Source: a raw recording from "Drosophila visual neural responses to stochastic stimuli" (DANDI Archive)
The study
The authors altered ion channel expression in single cell types of the Drosophila motion-detection circuit, to ask how the timing of excitatory and inhibitory inputs affects the speed tuning of the direction-selective T4 and T5 cells. Neurons in the optic lobe of living flies were imaged by two-photon microscopy during visual stimulation.

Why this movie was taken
It is one of many recordings made to measure the responses of individual cell types in control and manipulated flies; this excerpt was not chosen for its content. It shows Mi1 neurons, excitatory medulla inputs to T4, in a female fly with RNAi against the glutamate-gated chloride channel GluCl in Mi1. GCaMP6f brightens as calcium rises (930 nm excitation). One fluorescence panel; no labels identify structures. The clip lasts 0 to 59.69 s (195 frames, about 0.31 s apart), each frame averaging 4 raw frames at a stated 13 Hz, so faster changes are blurred. It covers raw frames 363-1142 of 11576. What was shown during the clip is not stored; horizontal stripes or uniform flicker are probably stray stimulus light. Stored frames appear already motion-corrected, so black margins and jumps may occur. Contrast is fixed, bleaching uncorrected, scale unrecorded, orientation uncertain.

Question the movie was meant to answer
Does Mi1 calcium fluorescence change over time in this fly, and if so where and with what time course?

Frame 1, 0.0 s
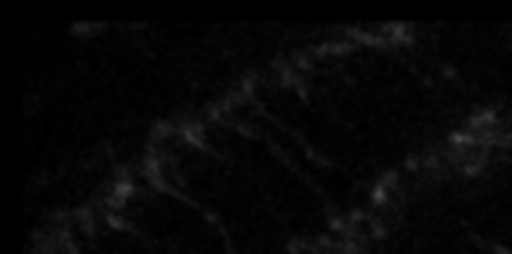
Mi1 neurons are repeated roughly once per column across the fly's medulla, each sending a thin neurite through the layers and spreading synaptic arbors at set depths. Here two bands of patchy GCaMP6f signal run roughly parallel, joined in part by faint, slender processes. They are probably the arbors of many neighbouring Mi1 cells in two layers. From other work, Mi1 has dendrites in M1 and M5 (PMC7655108) and outputs in M9/M10 (PMC6845231). A faint oval body, probably a soma in the cortex, lies outside one band, and a faint process leaves the other on its far side. The bands are therefore more probably M1 and M5, with M9/M10, where Mi1 contacts T4, out of view.

From other work, light lowers L1's glutamate release, so inhibitory GluCl channels on Mi1 close, Mi1 depolarizes, calcium enters and Mi1 releases acetylcholine onto T4. RNAi should reduce that channel, so the recording asks whether and how fast Mi1 calcium still changes. In an earlier study, Mi1-specific GluCl knockdown did not abolish ON responses (PMC6845231), so activity here would not be surprising.

At this moment the arbors are dim, with a few brighter varicosity-like spots in both bands. That suits low calcium, but brightness also depends on sensor amount and membrane density, so one frame cannot distinguish rest from weak activity.

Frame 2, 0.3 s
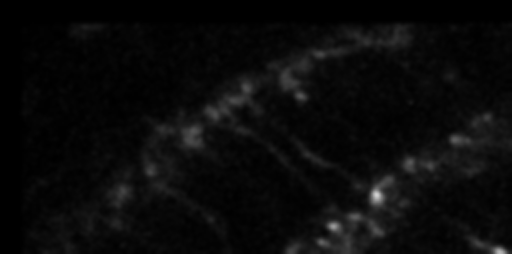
Calcium has probably begun to rise in some Mi1 columns. Within 0.3 s the boutons in both bands along the middle of the field brighten about two- to threefold. The brightest varicosity, in the band away from the soma, goes up nearly threefold, and the process leaving that band on its far side brightens too. Arbors at both ends of the opposite band hardly change.

Slight movement of the brain also contributes: the tissue shifts a little between the two frames, and neurites joining the bands become sharper, which a small depth change would explain. But the losses elsewhere are small beside the gains, and the gains fall in corresponding parts of both bands, as whole cells becoming active would produce. Movement alone is therefore the weaker explanation.

GCaMP6f can brighten within 0.3 s, and boutons, where calcium channels tend to cluster, would probably lead. If this is calcium, the same varicosities should later decay while the neurites stay in focus. Nothing here yet tests the GluCl knockdown.

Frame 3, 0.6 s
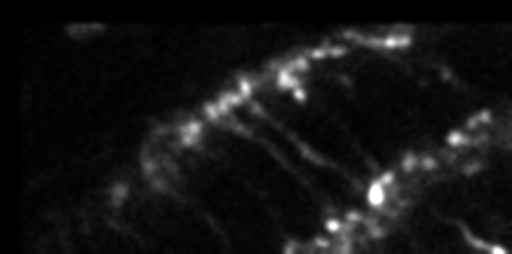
Calcium is now probably rising together in many neighbouring Mi1 cells. Along the middle of the band opposite the brightest varicosity, the same varicosities stay in place yet become about two and a half to four times brighter within one 0.3 s interval, and the two neurites leaving them brighten too. This continues the rise that began at 0.3 s, and a depth shift would not readily lift so many neighbouring arbors at once. The far-end arbors, almost unchanged at 0.3 s, now join in both bands.

Focus still changes: new neurite segments appear elsewhere and one near the dim end of that band fades, so the true calcium gain cannot be read off directly. The dim end gains least. Columns may differ in input, or sit at different depths.

A shared light increment could depolarize neighbouring columns together, with graded voltage opening calcium channels along each arbor. If so, residual GluCl or another input could be driving Mi1, but the stimulus is unknown. A later decay in steady focus would be the test.

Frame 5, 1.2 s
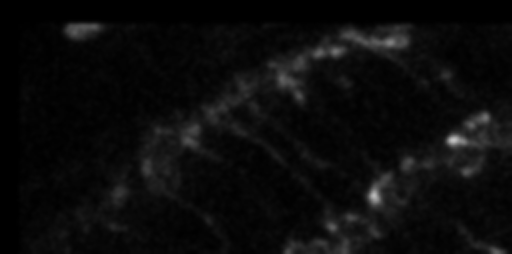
Calcium is probably falling again in the Mi1 cells, ending a rise that lasted about a second. The boutons that brightened most lose most of their signal by 1.2 s, while one neurite leaving them stays traceable. This partly meets the decay test and favours a real transient, though focus is not steady: the second neurite fades and looped arbors sharpen at one end of the opposite band.

The decline is staggered. Boutons mid-band drop sharply by 0.9 s, while a neighbouring cluster holds until then and falls by 1.2 s. In the opposite band, the brightest bouton dims late, and another farther along brightens at 0.9 s before dimming. Neighbouring columns may have received light changes at different times, or depth may differ.

As Mi1 repolarizes, calcium channels probably close and pumps clear calcium; GCaMP6f unbinding adds a few tenths of a second, so voltage probably fell earlier. Without the stimulus or a control, this cannot reveal GluCl's contribution.

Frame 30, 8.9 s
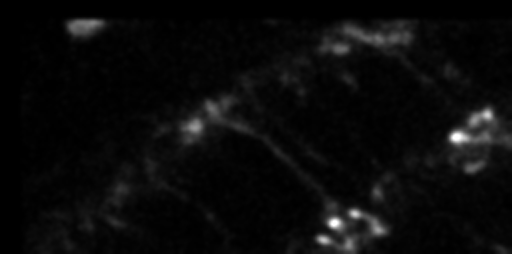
Single Mi1 columns are now raising calcium at different times, so these responses are local rather than shared across the medulla. By 2.5 s nearly all arbors are dim, completing the earlier decay. From about 4.3 s one cluster in the band with the looped arbors, its neurite and the boutons at the other end brighten together, probably as one Mi1 cell or a few adjacent ones. This column takes about 1.5 s to reach a high level, much slower than the first burst. Columns at the far end follow about a second later, from 5.2–5.5 s, and are near their maximum in both bands by 6.5 s. Both groups remain bright at 7.7 s and have declined only partly by 8.9 s.

The arbors between them stay dim, and neurite outlines stay in place, so movement cannot explain this.

Voltage probably spreads along each neurite, opening calcium channels at both arbors. Each column probably follows light at its own point in visual space. Mi1 can therefore still be excited despite the knockdown, through residual GluCl or other inputs, but response size and stimulus polarity remain untested.

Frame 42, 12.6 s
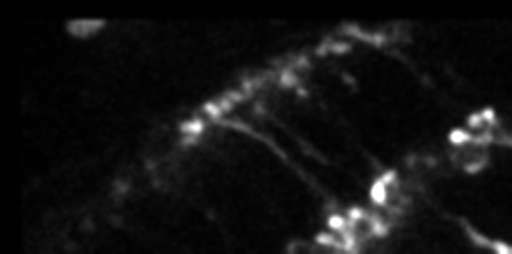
Mi1 cells in the previously quiet columns now raise calcium, while the active columns on either side keep theirs elevated. From 8.9 to 12.0 s those flanking boutons and the main neurite only fluctuate around a sustained level, with a brief gain near 9.5 s, so the partial decline I noted at 8.9 s did not continue.

The silent middle then begins to brighten weakly at 12.0 s, jumps at 12.3 s and is still climbing at 12.6 s. A chain of varicosities in the band opposite the looped arbors, slender neurites and one large bouton near those loops brighten together, suggesting whole-cell depolarization in one or several neighbouring Mi1 cells. A process leaving the looped band on its far side brightens with them, probably the same cell's neurite running on to a deeper layer. The main column gains modestly at the same moment, but the far-end boutons stay level, which argues against a global light artefact.

Sustained calcium in the flanks could reflect steady depolarization, repeated unresolved inputs or high sensor baseline. The sudden onset probably marks new local light input, but its polarity, and GluCl's part in it, remain unknown.

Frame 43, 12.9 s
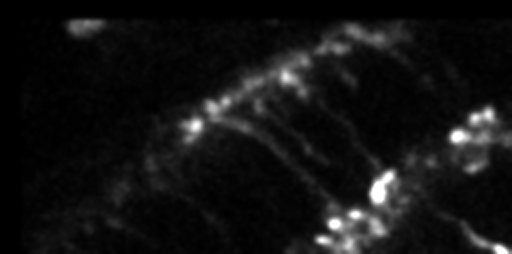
The newly active Mi1 column probably keeps its calcium high, and its two arbors can now be linked. A slender neurite becomes traceable from the large bouton near the looped arbors, which stays very bright, almost to a varicosity cluster in the opposite band, and that cluster brightens too. This supports the earlier suggestion of whole-cell depolarization: voltage probably spreads along this neurite and opens calcium channels in both layers.

The size of the gain is uncertain, because depth has probably shifted. The main neurite broadens and dims, the beaded varicosities nearest it change outline and some fade, and faint neurites appear at the dim end of that band. Such mixed gains and losses need no change in calcium. The flanking columns otherwise stay bright, so there is no sign of a shared decay after the onset at 12.6 s. Whether the new column's signal is sustained or brief needs later frames, and GluCl's contribution remains untested.

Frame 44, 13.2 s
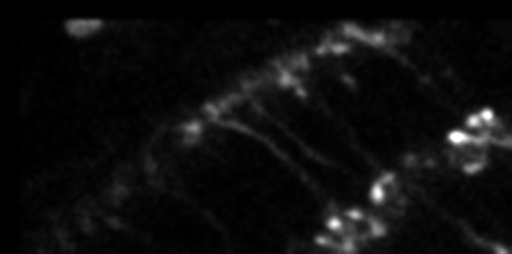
The middle Mi1 column is already losing calcium, about 0.9 s after its jump at 12.3 s, and the main column falls with it. The middle column's large bouton dims, the short extension beside it drops more, and the slender neurite and the varicosity cluster in the opposite band fade. A fall in both arbors fits repolarization of the whole cell: calcium channels close and pumps clear calcium, blurred by GCaMP6f's own decay. My 12.9 s expectation of sustained calcium now looks wrong, though the bouton remains well above its quiet level.

The main column's outer boutons lose about half their brightness in this one interval, while its looped boutons lose only about a fifth. Its neurite dims too, although it and its neighbour look sharper, so a small focus shift blurs the size of the fall.

The far-end boutons stay bright, which argues against a uniform light artefact. Neighbouring Mi1 columns therefore differ in when their excitation ends, perhaps because each receives a different local light sequence. GluCl's contribution remains untested.

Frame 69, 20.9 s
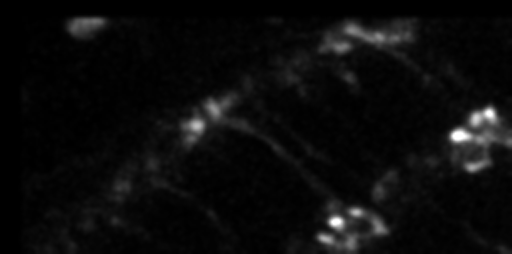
Mi1 calcium falls column by column between 13.2 and 14.8 s, then climbs again in only some columns. The middle and main columns drop first, reaching half by about 13.3–13.6 s, and the main column is nearly dark by 14.8 s. As they fall, an arbor at the far end of the outer band brightens briefly, together with its neurite, at 13.5–13.8 s. The far-end inner boutons hold until 14.2 s and then only halve. By 15.7 s the looped boutons, the main neurite and the boutons at its other end have recovered together, as have the far-end boutons, and all stay elevated with fluctuation through 20.9 s. The middle column stays low in both layers.

The already dim arbors at the end of the outer band barely change, which argues against lost laser power, though a small depth shift may contribute.

The sequence resembles the earlier one: a middle-column rise, a fall across columns, then flanking activity. It hints that stimulus epochs repeat, and the staggered fall suits light leaving neighbouring columns at different moments.

The flanking columns are probably driven repeatedly or steadily by local light, opening calcium channels along whole cells. Whether residual GluCl carries that drive remains untested.

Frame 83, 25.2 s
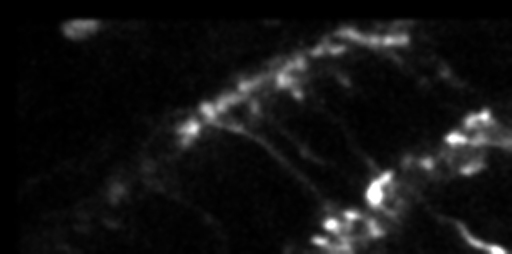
The middle Mi1 column raises its calcium again, about 12.6 s after its previous jump at 12.3 s, which strengthens the idea that stimulus epochs repeat. From 20.9 to 23.7 s it stays nearly quiet while the flanking columns hold their elevated calcium. Its large bouton gains slightly by 24.6 s, then jumps at 24.9 s together with the small boutons beside it, a slender neurite and the varicosity chain in the opposite band, again as whole-cell depolarization would produce, perhaps in several neighbouring Mi1 cells.

An arbor at the far end of the outer band, with its own neurite, brightens about a second earlier, from 24.0 s. At 13.5 s it had followed the middle column, so the order of neighbouring columns has changed.

The flanking boutons barely change at the jump, so it is column-specific. The process beyond the looped band rises in step with the bouton and is probably that cell's neurite continuing inward.

In a second fly of the same genotype, Mi1 brightens at matching points of its session. The shared timing suggests that stimulus light rather than spontaneous activity drives these rises, but response size and residual GluCl's share need controls.

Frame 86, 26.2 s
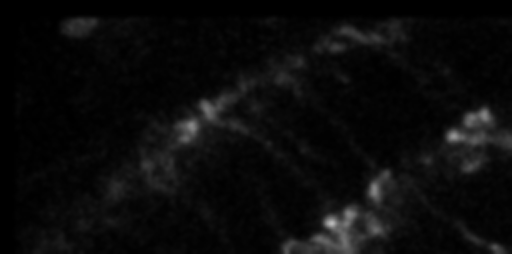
Mi1 calcium is falling across nearly all the active columns, a decline like the one by 14.5 s, and the middle column's activation again just precedes it. The far outer arbor and the varicosity chain fade first, at 25.2–25.5 s, while the middle column's large bouton still looks very bright, though display saturation may hide its early decline. The far-end inner boutons drop sharply by 25.8 s, to little over half. The large bouton dims slightly by then and falls steeply by 26.2 s, as do the looped boutons, and all remain above background.

With the rises at 0.6 and 12.6 s, this makes three similar sequences about 12 to 12.6 s apart, strengthening the case for repeating stimulus epochs. Faint arbors near the dim end gain slightly, so a uniform light loss is unlikely, but depth has probably shifted and exaggerates some losses.

Light probably dims or ends, letting Mi1 repolarize, its calcium channels close and pumps clear calcium, with GCaMP6f slowing the visible fall. Glutamate from L1 acting through residual GluCl could speed repolarization, but simple loss of excitation would also suffice.

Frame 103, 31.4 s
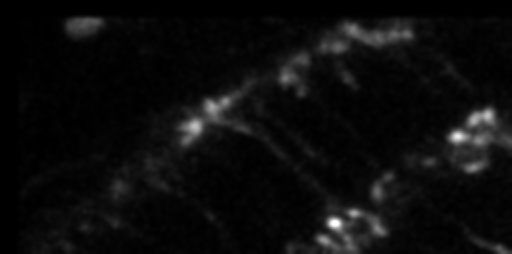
The main Mi1 column falls quiet for about two seconds and then raises calcium again, while the far-end column never goes fully silent. By 27.1 s the looped boutons, main neurite and opposite boutons have dimmed sharply. They stay low through 28.9 s, apart from a slight partial recovery, then climb together from 29.5 s and remain high. The neurite peaks near 30.5–30.8 s. This again fits whole-cell depolarization opening calcium channels in both layers.

The far-end inner boutons fell to about half by 26.2 s but regain most of it by 27.4 s, before the main column, and then fluctuate, with a dip near 29 s. The decline I called shared at 26.2 s was therefore only partial there. The order also differs from the first sequence, when this column lagged, so epochs probably resemble each other without repeating exactly.

By 31.4 s another cluster farther along the opposite band brightens, with a crescent-shaped bouton beside the loops, possibly the middle column; a depth shift could contribute. Light reaching each column is the likely driver, and GluCl's share remains unresolved.

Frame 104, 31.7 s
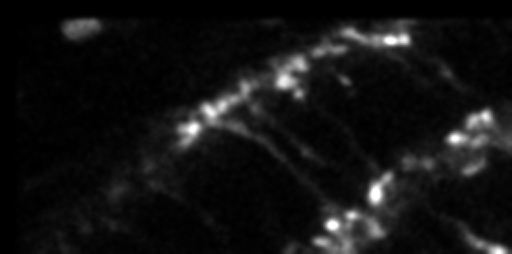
The middle Mi1 column is driven again: the weak rise suspected at 31.4 s becomes a strong calcium increase within 0.3 s. The crescent-shaped bouton beside the loops turns into the familiar large bright bouton, so it did belong to this column. The slender neurite leading from it becomes traceable, and the varicosity chain in the opposite band brightens. Gains at both ends of the neurite again fit whole-cell depolarization opening calcium channels in both layers, probably in one or a few neighbouring cells.

The far outer arbor nearly triples in the same interval and its own neurite brightens, while the far-end inner boutons hold steady, so another Mi1 cell is probably activated at the same moment as the middle one. The main column is less convincing: its outer boutons gain by about a third while its looped boutons do not, so a small depth shift or display saturation may explain the difference.

This onset comes only about 6.5 s after the one at 25.2 s, which weakens my proposed 12.6 s repeat. The column probably follows a less regular local light sequence; GluCl's share remains untested.

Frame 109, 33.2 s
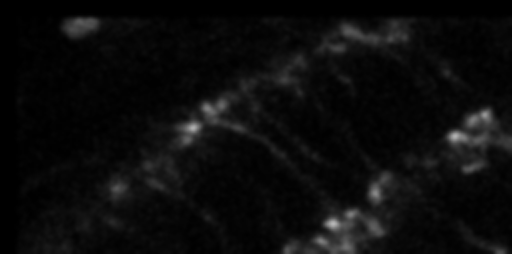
Mi1 calcium peaks in the middle columns, then falls across most active columns by 33.2 s. First, a neighbouring Mi1 cell probably joins: at 32.0–32.3 s a varicosity in the band opposite the loops and the neurite leaving it brighten together, while the main neurite barely changes. The varicosity cluster farther along is past its best by 32.3 s, but the large bouton stays very bright through 32.6 s and then drops steeply, perhaps because its layer clears calcium more slowly or display saturation hides its early decline.

The fall probably reflects repolarization as excitation ends, blurred by GCaMP6f's decay. Looped boutons stay partly elevated, and faint arbors at the dim end gain slightly, arguing against uniform light loss, although depth shifts contribute.

The far-end boutons dim sharply in one band but only modestly in the other, so my treating them as one column may be wrong. Again a middle-column rise precedes a broad decline, supporting a recurring sequence, though not a fixed 12.6 s one.

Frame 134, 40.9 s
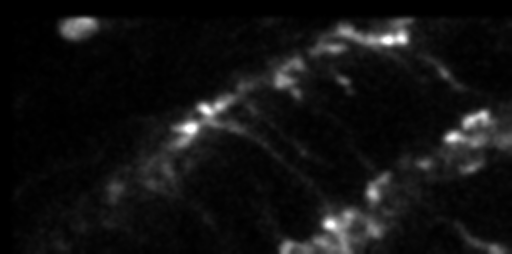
Mi1 calcium collapses across the active columns, then returns column by column. By 34.5 s the main neurite and its boutons in both bands are almost dark, and the far-end boutons are much dimmer. Faint arbors at the dim end barely change, so loss of excitatory drive is likelier than laser loss. Far-end boutons in the looped band recover by 35.4–35.7 s, and the main column follows in both layers from 36.3 s, then stays high.

By 40.9 s the middle column's bouton and varicosity cluster brighten. The far outer arbor and its neurite lead them, from about 40.2 s, some 5 s after the looped-band boutons recovered, supporting my doubt that these far-end arbors form one column. The tissue also shifts slightly sideways from 40.6 s, so a depth change may add to these gains. This middle onset, about 9 s after the last, again argues against a fixed period.

An oval body outside the opposite band also dims and recovers. It is probably a Mi1 soma; since these lie in the medulla cortex, that band would be the outermost, M1. A neurite leaves the loops' band on its far side, so the loops are probably M5 rather than M9/M10.

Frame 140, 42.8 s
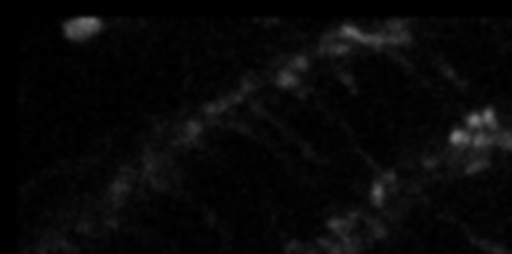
Mi1 calcium is collapsing again in most active columns, and the two arbors of each column fall almost together. The main column's outer boutons begin to decline at 41.8 s and reach half by about 42.1 s; its looped boutons reach half about a tenth of a second later. The middle column's outer cluster peaks at 41.2 s, before its large inner bouton at 41.8 s, yet both are still bright at 42.2 s and fall to half at 42.4–42.6 s, the inner one slightly first. The middle column therefore outlasts the main one by 0.2–0.5 s.

Probably excitation ends and calcium channels close throughout each cell. Differences this small between layers are within one frame and need no difference in clearance. From other work, Mi1 receives glutamate in both M1 and M5 (PMC6845231), so residual GluCl would not obviously single out the outer arbor.

The far-end inner boutons are still bright at 42.5 s and about half as bright by 42.8 s, after their outer neighbours had fallen, again suggesting separate columns. The tissue was displaced sideways until about 41.5 s, so a depth change may shape the peaks, though not the fall in all columns. The middle-column rise has once more preceded a broad decline.

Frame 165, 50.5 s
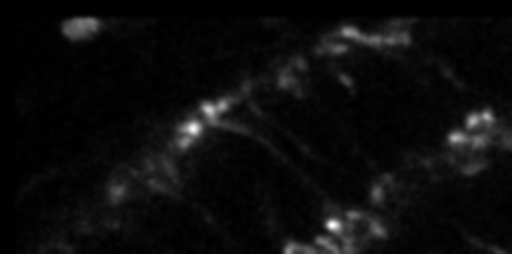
Mi1 calcium completes its collapse and then returns in the same order as after the previous one. By 43.7 s the main and middle columns are almost dark in both layers, and the far-end inner boutons are near their dimmest. Those boutons first flash briefly at 44.9 s and fall back by 45.5 s before recovering at 45.8–46.2 s, while the main column shows only a weak pulse. From 46.5 s its outer boutons, neurite and inner boutons all brighten strongly, again as whole-cell depolarization would produce. They stay high through 50.5 s, with a modest dip near 48.0 s. The far outer arbor rises later, near 49.2–49.8 s, and the middle column remains low.

This order suggests that light reaches neighbouring columns in a similar sequence each time. The probable soma shows the same flash, dip and recovery as the far-end boutons, so it probably belongs to a Mi1 cell there rather than to the main column.

Arbors and a neurite at the dim end sharpen during the collapse, so laser loss is unlikely; whether they are active out of phase or a depth shift reveals them is unclear. GluCl's share remains untested.

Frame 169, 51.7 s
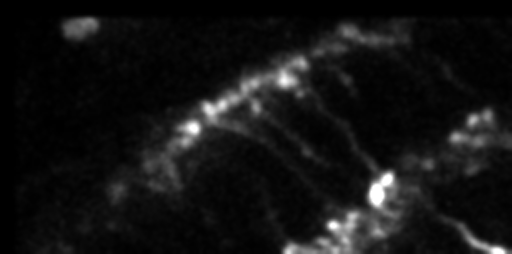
The middle Mi1 column raises its calcium again, about 10.5 s after its last onset, and this time its inner arbor leads. The large inner bouton gains from 50.8 s, while its outer cluster stays fairly dim through 51.1 s. Both then jump at 51.4 s, and by 51.7 s the whole neurite between them is traceable, the clearest evidence yet that these arbors belong to one cell.

The two arbors rose almost together at 25.2 and 31.7 s, so this inner lead is not a fixed property of the cell. It may reflect weak depolarization that the larger bouton reports better, or a neighbouring cell's contribution.

By 51.7 s a neighbouring beaded neurite and a chain of outer varicosities also brighten, so another Mi1 cell probably joins. The main outer boutons gain by about a third from 51.1 s while far-end boutons dim slightly, so the gain is local, though depth may shift slightly.

The process beyond the inner band brightens in step with the bouton, as at 25.2 s, and reaches back to its arbor. It is probably this Mi1 cell's own neurite passing through M5 toward M9/M10, so the whole cell is now seen depolarizing across layers.

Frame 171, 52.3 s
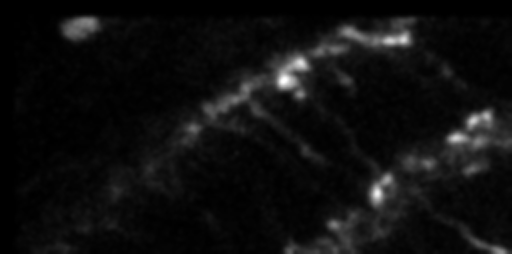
Most active Mi1 columns now lose calcium, while arbors on the other side of the middle column gain it. The main column's outer boutons, the loops and the process continuing inward from the middle cell already fade by 52.0 s and dim further by 52.3 s, probably because excitation ends and calcium channels close. The middle column's large inner bouton holds at 52.0 s and has dimmed by about a third at 52.3 s, some 0.9 s after its jump. Its outer cluster is still near its peak then, so the order of its two arbors varies from event to event, or these arbors include different cells.

At 52.3 s an arbor at the far end of the outer band more than triples within one 0.3 s interval, and the far-end inner boutons have gained by about a quarter since 51.7 s. The outer arbor also sharpens, so a depth shift may contribute, but it brightened in the same way just after the middle column at 13.5 s. Fresh local depolarization is therefore likely, which argues against uniform light loss. At 24.9 and 40.9 s the same arbor led the middle column instead, so light may move across these columns in different directions on different passes. GluCl's share remains untested.

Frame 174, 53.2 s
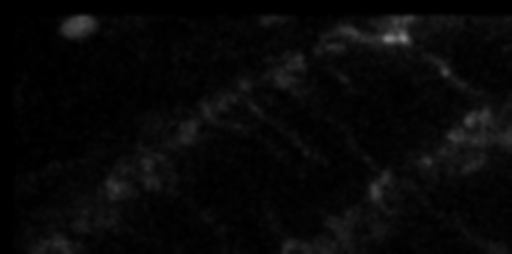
Mi1 calcium is collapsing column by column, and the column beyond the middle one is the last to fall. The middle column's outer cluster, still bright at 52.3 s, drops steeply by 52.6 s as its inner bouton keeps fading. The far-end inner boutons hold until 52.6 s and then decline, while the far outer arbor stays very bright through 52.9 s and falls only by 53.2 s. A neurite leaving that outer arbor is bright with it. It runs toward the inner band, but its time course follows the outer arbor and not the inner boutons in view, so these are probably different cells.

Excitation probably ends at different times in neighbouring columns, as a moving or spatially varying light pattern would produce; calcium channels then close and pumps clear calcium. The probable soma fades with the far-end boutons. Late brightness in one outer arbor, and slight gains at the dim end, argue against laser loss.

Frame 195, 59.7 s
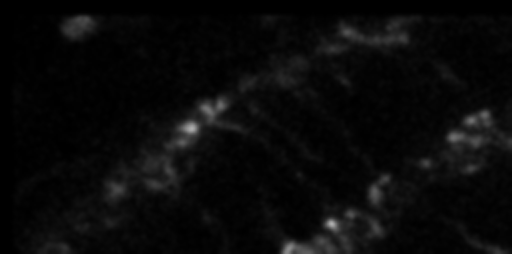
Mi1 calcium finishes its collapse, stays low for about a second, then returns in the main and far-end columns while the middle column stays quiet. By 54.2 s nearly all the active arbors are dim. At 55.4–55.7 s the far-end inner boutons and the main column begin to rise almost together. By 56.3–56.6 s the main outer varicosities, their neurite and the loops are all bright, as whole-cell depolarization and calcium entry in both layers would produce.

The main column has now recovered near 36.3, 46.5 and 56.3 s, so recent sequences recur about every 10 s, more regularly than the earlier ones. Light reaching these columns probably repeats.

After 56 s the response pulses about once a second. The main column brightens at 56.6, 57.5 and 58.5 s, and the probable soma and far-end boutons share the pulses, then dim by 59.7 s while the main column stays up. Repeated brief excitation would explain this, though small movements may add to it.

Sustained levels are also lower than at 7–12 s: the looped and far-end inner boutons reach less than half. Weaker light, adaptation or a slow depth drift could be responsible. Mi1 calcium still rises repeatedly despite the RNAi; without controls, residual GluCl's share remains unknown.

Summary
Mi1 neurons repeat roughly once per column across the medulla. The two bands here are probably their dendritic arbors in M1 and M5 (layers as in PMC7655108), with neurites running on toward the M9/M10 outputs, out of view. From other work, light lowers L1 glutamate release, inhibitory GluCl channels on Mi1 close, Mi1 depolarizes and acetylcholine reaches T4. RNAi should reduce GluCl here.

After a brief rise peaking at 0.6 s, most arbors were dim by 2.5 s. The main column brightened from 4.3 s and the far-end column from about 5.3 s. Both stayed elevated while the middle column was silent, until it joined at 12.3 s. The middle and main columns then collapsed by 14.8 s, while the far-end inner boutons only halved.

The middle column rose again at 24.9, 31.7, 40.9 and 51.4 s, each time shortly before a broad though sometimes partial decline. The main column recovered near 15.4, 29.5, 36.3, 46.5 and 56.3 s. Outer arbors, neurites and inner boutons often brightened together, as whole-cell depolarization would produce.

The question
The movie answers clearly that Mi1 fluorescence changes and where, but only partly with what time course. Columns change at different times while neurites stay in place and quiet arbors keep their brightness, so calcium is the likeliest cause.

The middle column's bursts rise in about 0.3–0.9 s and last 1–2 s. The main and far-end columns rise over about 1–1.5 s and stay up for about 3–10 s. Falls take about 1–2 s. Sustained levels in the inner boutons of the main and far-end columns drop by more than half over the minute, while the middle column's bursts still reach the display ceiling. Adaptation, weaker light or slow depth drift could explain that. Frame averaging, GCaMP6f kinetics and saturation limit all estimates.

A second GluCl-RNAi fly, recorded over the same stretch of its session, brightens at 0.6, 12.3, 25.5, 32.6, 41.2 and 51.7 s, matching the middle column. A slowpoke-RNAi fly shows a similar series with differences of up to about 2 s. The bursts are therefore probably driven by a shared stimulus. The one control movie opened covers another stretch and shows no comparable bursts, so neither light polarity nor the knockdown's effect can be read. In an earlier study, Mi1-specific GluCl knockdown did not abolish ON responses (PMC6845231), so activity here is not evidence that the RNAi failed.

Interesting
1. The middle column's bursts recur at irregular intervals (about 12.5, 12.5, 6.5, 9 and 10.5 s), yet the second fly repeats them. Confidence is high that they follow the stimulus and not interaction between columns or spontaneous activity. What light event they mark is unknown; stimulus records and receptive-field maps would tell.

2. A far outer arbor changes its order relative to the middle column: it follows by about 1 s at 13.4 and 52.2 s, leads by about 0.6–0.9 s at 23.9 and 40.2 s, and rises with it at 0.5 and 31.5 s. A light pattern crossing neighbouring receptive fields in different directions would do this. Confidence is moderate; aligning traces to stimulus motion would test it. By contrast, outer and inner arbors of one column differ little, by 0.5 s at most and in no fixed order.

3. The process beyond the inner band follows the middle column's bouton closely and reaches back to its arbor. It is probably the same Mi1 cell's neurite passing from M5 toward M9/M10, so calcium rises along much of the cell. Confidence is moderate to high. Single-cell labelling and a z-stack would confirm it and show whether the unseen output arbor follows the same time course.

